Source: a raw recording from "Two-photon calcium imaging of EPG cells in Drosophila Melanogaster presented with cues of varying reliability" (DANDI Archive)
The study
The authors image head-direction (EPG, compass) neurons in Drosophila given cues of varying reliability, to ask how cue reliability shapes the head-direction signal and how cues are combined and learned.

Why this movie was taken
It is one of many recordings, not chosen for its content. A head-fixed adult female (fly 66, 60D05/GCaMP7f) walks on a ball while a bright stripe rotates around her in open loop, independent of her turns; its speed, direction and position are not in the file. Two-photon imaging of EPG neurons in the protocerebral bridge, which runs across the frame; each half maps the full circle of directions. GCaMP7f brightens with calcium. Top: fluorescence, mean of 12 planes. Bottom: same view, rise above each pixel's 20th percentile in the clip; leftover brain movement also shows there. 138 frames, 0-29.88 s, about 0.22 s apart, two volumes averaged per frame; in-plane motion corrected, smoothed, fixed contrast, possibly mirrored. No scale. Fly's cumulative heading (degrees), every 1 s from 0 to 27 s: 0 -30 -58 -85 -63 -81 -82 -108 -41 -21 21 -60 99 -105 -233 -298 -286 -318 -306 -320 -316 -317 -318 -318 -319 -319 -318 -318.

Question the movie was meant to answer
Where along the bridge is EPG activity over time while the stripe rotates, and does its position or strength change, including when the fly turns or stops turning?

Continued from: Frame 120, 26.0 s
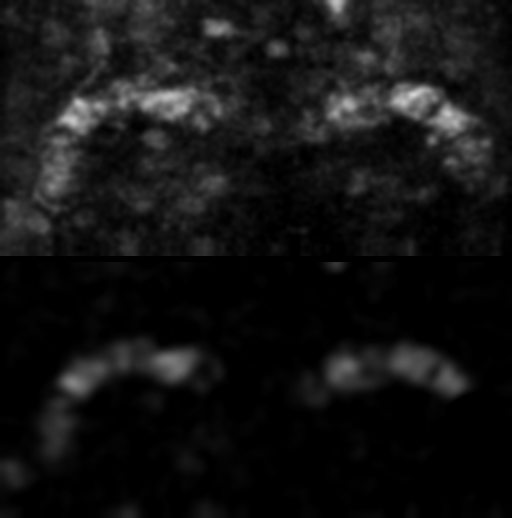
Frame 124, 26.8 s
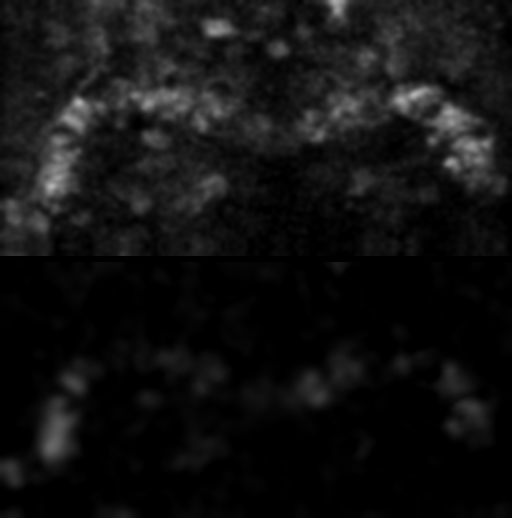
The compass abandons its mid-bridge position and shifts weak activity toward the map's seam, although the fly still is not turning (-318 degrees at 26 and 27 s). At 26.2 s the forward maximum briefly strengthens in the left half. The EPG axons there then lose calcium, fastest from 26.6 to 26.8 s, while the left lateral arm gains it from 26.4 s and becomes the strongest site. In the right half, activity passes outward to the lateral end as a glomerulus near the midline also brightens.

The outward passage suggests forward motion across the seam, probably stripe-driven, but the reviving left arm and right midline flank could equally mean a return backward. Both flanks rise together, so the direction is uncertain. Recurrent excitation seems too weak to rebuild a strong bump yet.

The strongest activity lies just forward of the seam, where the bump passed near 22.9 s, rather than at the position it held at 22.2 s. The spots above, which were already fading when the bump last left the seam, do not rebrighten; with the bridge so weak and only just shifting, this says little about their tuning. Midline tissue brightens faintly, so a small focus shift may contribute.

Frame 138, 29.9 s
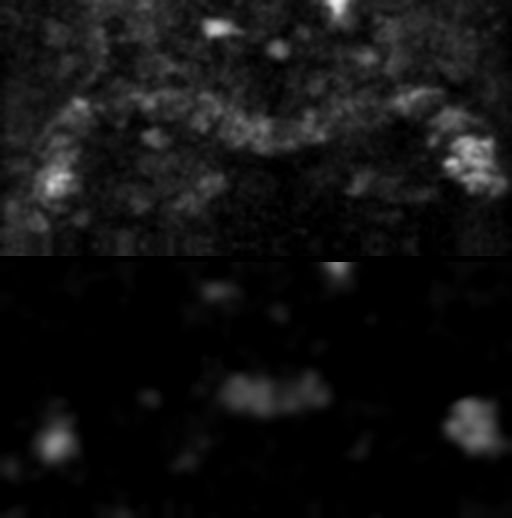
The compass resolves its weak, divided state by returning to the map's seam, where it builds a narrow bump and holds it. By 27.3 s EPG axons in the left lateral arm and near the right midline gain calcium while the right lateral end dims. The trailing activity is then on the forward side: by 28.4 s the left arm's medial part and the right half's outer midline flank have faded, as the midline glomeruli and right lateral end brighten. This last adjustment is a backward step of about one glomerulus. It does not show which way activity left the mid-bridge at 26.8 s, because old and new sites were active together then; a forward crossing that overshot remains as possible as a jump back.

A stripe rotating steadily forward would not readily cause the backward step, though a reversal might; settling toward a stable network state is also possible. Heading is unrecorded after 27 s, so a turn cannot be excluded. Recurrent excitation and inhibition probably sustain the steady bump until 29.9 s, although it is weaker than at the same position earlier. The spots above rebrighten with it, further support that they are tuned to this heading, though a small focus shift could contribute.

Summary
Each EPG neuron joins one ellipsoid body wedge to one bridge glomerulus, so a single compass bump appears once in each half of the bridge. In other work, recurrent excitation and broad inhibition sustain it, PEN neurons move it during turns, and ring neurons tie it to visual cues.

Here the bump starts mid-bridge and until about 7 s largely follows the fly's turns, including reversals. It reaches the map's seam at 8.7 s, spreads around the ring at 10.3 s, crosses forward and re-forms strongly mid-bridge by 12.4 s. It advances more slowly from 12 to 15 s, reaches the seam again by 18.3 s, and holds there until 22.5 s. It then advances although she is not turning, weakens and splits by 26.0 s, and returns to a narrow seam bump, held to 29.9 s.

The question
Partly answered. EPG activity occupies matching positions in the two halves, and both position and strength change. By 26 s the bump has gone forward by nearly two full laps (about 700 degrees), returning to the same place about every 12.4 s (29 degrees per second), whereas she turned only 318 degrees in that direction. Self-motion therefore cannot account for most of its travel, and pull from the rotating stripe is the leading explanation, though without stripe position drift is not excluded. Small turns add steps and reversals (0-7, 15-17 s); the recorded swing to 99 degrees (11-12 s) does not move it back, and the large turn from 13 to 15 s moves it only one glomerulus. After she stops turning, it both holds (20.3-22.5 s) and moves (22.7-26 s). Seam glomeruli always look dimmer, but at matched positions the bump is also about a third or more weaker after she stops than during turning. This fits other work in which bump amplitude rises with rotational speed (PMC9729112). Heading is unknown after 27 s.

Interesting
1. The bump pauses at nearly the same seam position near 9, 20 and 29 s. The network may have a preferred state, or the stripe may be passing behind her, where she could not see it. Confidence is low. Test: align bump position to the stripe, then repeat in darkness.

2. EPG activity broadens or splits before larger moves (10.3, 17.9, 26.0 s). Old and new headings may compete when cues conflict, with inhibition choosing one. Confidence is moderate for the spread, low for the cause, because slow GCaMP7f and frame averaging blur fast motion. Test: image faster with known stripe motion, and weaken Δ7 or ring-neuron output.

3. The spots above the bridge brighten in turn as the bump circulates: two near the midline while it is at the seam (about 10 and 20 s), one beside them slightly later (11.3 and 21 s), and one above the left half when it is mid-bridge (12-13 s), where a thin process links it to the bridge. They are probably EPG cell bodies or neurites, each with its own preferred heading. Confidence is moderate to high, since they rise and fall in opposite directions. Test: correlate soma and glomerular calcium over many rotations, with sparse labelling.

